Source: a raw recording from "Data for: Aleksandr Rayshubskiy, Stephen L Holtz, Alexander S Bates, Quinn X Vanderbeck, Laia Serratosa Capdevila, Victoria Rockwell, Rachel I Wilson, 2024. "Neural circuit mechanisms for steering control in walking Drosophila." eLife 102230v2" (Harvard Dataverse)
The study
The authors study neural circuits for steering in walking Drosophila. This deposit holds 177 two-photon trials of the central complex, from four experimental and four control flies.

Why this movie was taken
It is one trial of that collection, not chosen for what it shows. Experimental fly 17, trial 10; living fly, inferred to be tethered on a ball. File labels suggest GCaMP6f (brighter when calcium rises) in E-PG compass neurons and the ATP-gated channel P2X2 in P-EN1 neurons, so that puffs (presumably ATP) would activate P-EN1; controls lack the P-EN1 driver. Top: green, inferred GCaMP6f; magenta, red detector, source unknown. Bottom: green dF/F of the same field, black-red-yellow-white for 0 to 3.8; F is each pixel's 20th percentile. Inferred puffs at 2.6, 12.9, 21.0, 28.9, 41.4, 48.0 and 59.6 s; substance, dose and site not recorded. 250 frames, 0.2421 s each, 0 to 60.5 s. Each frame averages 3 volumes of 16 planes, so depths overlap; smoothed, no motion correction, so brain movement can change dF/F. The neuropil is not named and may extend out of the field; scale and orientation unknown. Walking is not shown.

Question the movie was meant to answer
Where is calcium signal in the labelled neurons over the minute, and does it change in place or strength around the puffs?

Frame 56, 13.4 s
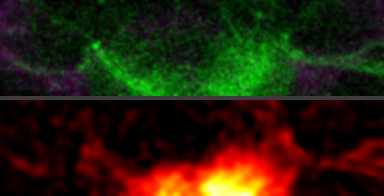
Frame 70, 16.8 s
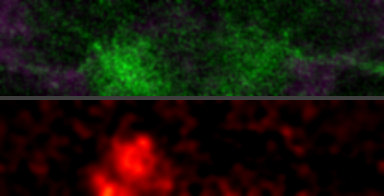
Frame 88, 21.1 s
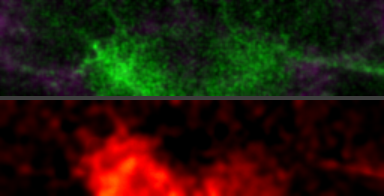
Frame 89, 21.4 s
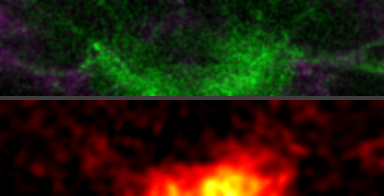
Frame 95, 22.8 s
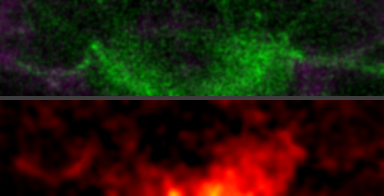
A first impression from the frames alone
After some puffs the bump goes on round the ring to its starting flank, while after others it backs up. Seen: after puff 5 activity climbs the far flank (44.7 s), crosses the top (45.7 s) and reaches the original flank (46.7 s). Puffs 2 and 6 probably end the same way, although their last step over the top is not resolved. After puffs 3 and 4 activity instead reverses through the lower arc (23.1, 30.9 s). Where the bump entered through the lower arc (puffs 2 and 6), this would add up to roughly a full revolution. Re-brightening in new wedges (15.6, 44.7, 50.1 s) argues against simple indicator decay. Inference: the puff may set the landing site, while a separate turning signal, cue or attractor bias sets the exit direction. A shared end point reached from opposite directions suggests a preferred phase, perhaps a cue or corrective turning.

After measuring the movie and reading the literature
Displaced compass bump leaves by either way round
After a chemical puff throws the fly's internal compass signal to a fixed spot, the signal later moves to one side of the ring, clearly over the top in one of six cases and by the lower route in at least two, which fits the jumps and later turns the source paper already describes.

Tests first. The claim needs (a) an ordered passage, (b) a return to the bump's own start beyond chance, (c) a trustworthy winding count, and (d) the fly's turning. (a) holds for 1 of 6 puffs. (b) came out negative. (c) failed, because the phase makes steps up to 161 deg between frames. (d) cannot be run, since walking is not shown.

The E-PG neurons form a ring in the ellipsoid body, and one bright bump on it marks the fly's sense of heading. Puffs meant to excite P-EN1 neurons throw that bump to a fixed place at the lower right (124-143 deg for puffs 1-6, resultant 0.99). This holds in 4 of 4 experimental movies from three flies and not in the one control movie.

After puff 5 the bump travels: it climbs the right flank, passes the top wedges (z 5.0-5.6, nothing at the bottom) and comes down the left flank in order over about 3.5 s. After puffs 3 and 4 it leaves by the lower arc. Brain motion (at most 0.5 px) and saturation do not make this.

The rest is weaker. Puff 2's last step is unresolved, and its left peak comes with signal at the bottom, not the top. Puff 6 is mostly a one-frame switch with a faint top arc. Each frame averages three volumes, so fast movements blur into crossfades; in fly 19 one entry shows the old and new bumps together. Before puffs 4 and 5 the bump was dim. Part of the lower arc is outside the field, and jump size moves with the assumed ring shape.

The bump came back near its start after 5 of 6 puffs, but shuffled starts give 4.7 of 6 (P = 0.68), the left flank is its usual place away from puffs (30 of 59 clear frames), and the control bump came back in 4 of 6. So a preferred side is seen; a correction of the puff's error is not shown here. A dim top return appears in one other fly, and lower exits in fly 19.

The source paper, the nearest known work opened, reports the fixed landing, large jumps by design, and compensatory returns in 40% of trials, typically by the shortest path. Opposite exits near half a turn, plus spontaneous turns, would follow (inference). What remains new is one pair of puffs, 3 and 6, with similar starts and apparently opposite exits. It does not establish a full revolution.

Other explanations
1. Spontaneous turns and a preferred resting side, no correction (about 0.35, included above). For: return not above shuffled starts (P = 0.68); left flank in 30 of 59 clear frames away from puffs; control returns 4 of 6; left flank reached after puff 4, which started near the top. Against: the paper reports corrective turns in 40% of trials.
2. Residual asymmetric P-EN1 drive or attractor relaxation without walking (about 0.08). For: the landing peak stays bright about 1-2 s. Against: re-brightening at new wedges 3-6 s later in varying directions.
3. Crossfade between two peaks, sharpened by averaging three volumes per frame (0.242 s) and by indicator decay. Seen at one fly19 entry (frame 24); possible for the puff 2 and 6 exits; does not fit puff 5, where the top wedges peak in order.
4. Brain motion or display artefact (under 0.02): shifts at most 0.5 px.

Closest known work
Nearest: PMC12279373 (opened), same experiment and deposit. Same: fixed landing, later return, returns in both directions. Left as new: only opposite exits from a similar start and landing (one pair, puffs 3 and 6, the latter unresolved).
PMC10881397 (opened at passages): 180 deg jumps of the visual world evoke rapid corrective turns; PFL2 raises turning speed without fixing direction, and one example fly turned right after some PFL2 pulses and left after others. Differs: no P-EN1 bump jump.
PMC10881393 (opened at passages): 90 and 180 deg virtual rotations followed by return to a goal. Differs: visual jumps.
Green et al. 2019 (cited by the source as the original P-EN1 stimulation result) was not found in the search and was not opened.

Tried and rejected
Return to the individual start against shuffled starts: negative in all five movies tested. Unwrapping phase through each inter-puff interval: net values 37, 18, 142, 370, -245, -353 deg contain single-frame steps up to 161 deg, so the winding number cannot be trusted. Full revolution for puff 5: rejected, entry through the lower arc is not shown. Puff 4 as a clear reversal: rejected, start near the top and uncertain. Not possible here: alignment with ball rotation or a visual cue (not in the movies), imaging of the whole lower arc, no-puff control (unusable). Control fly03 and no-puff fly23 were not opened.

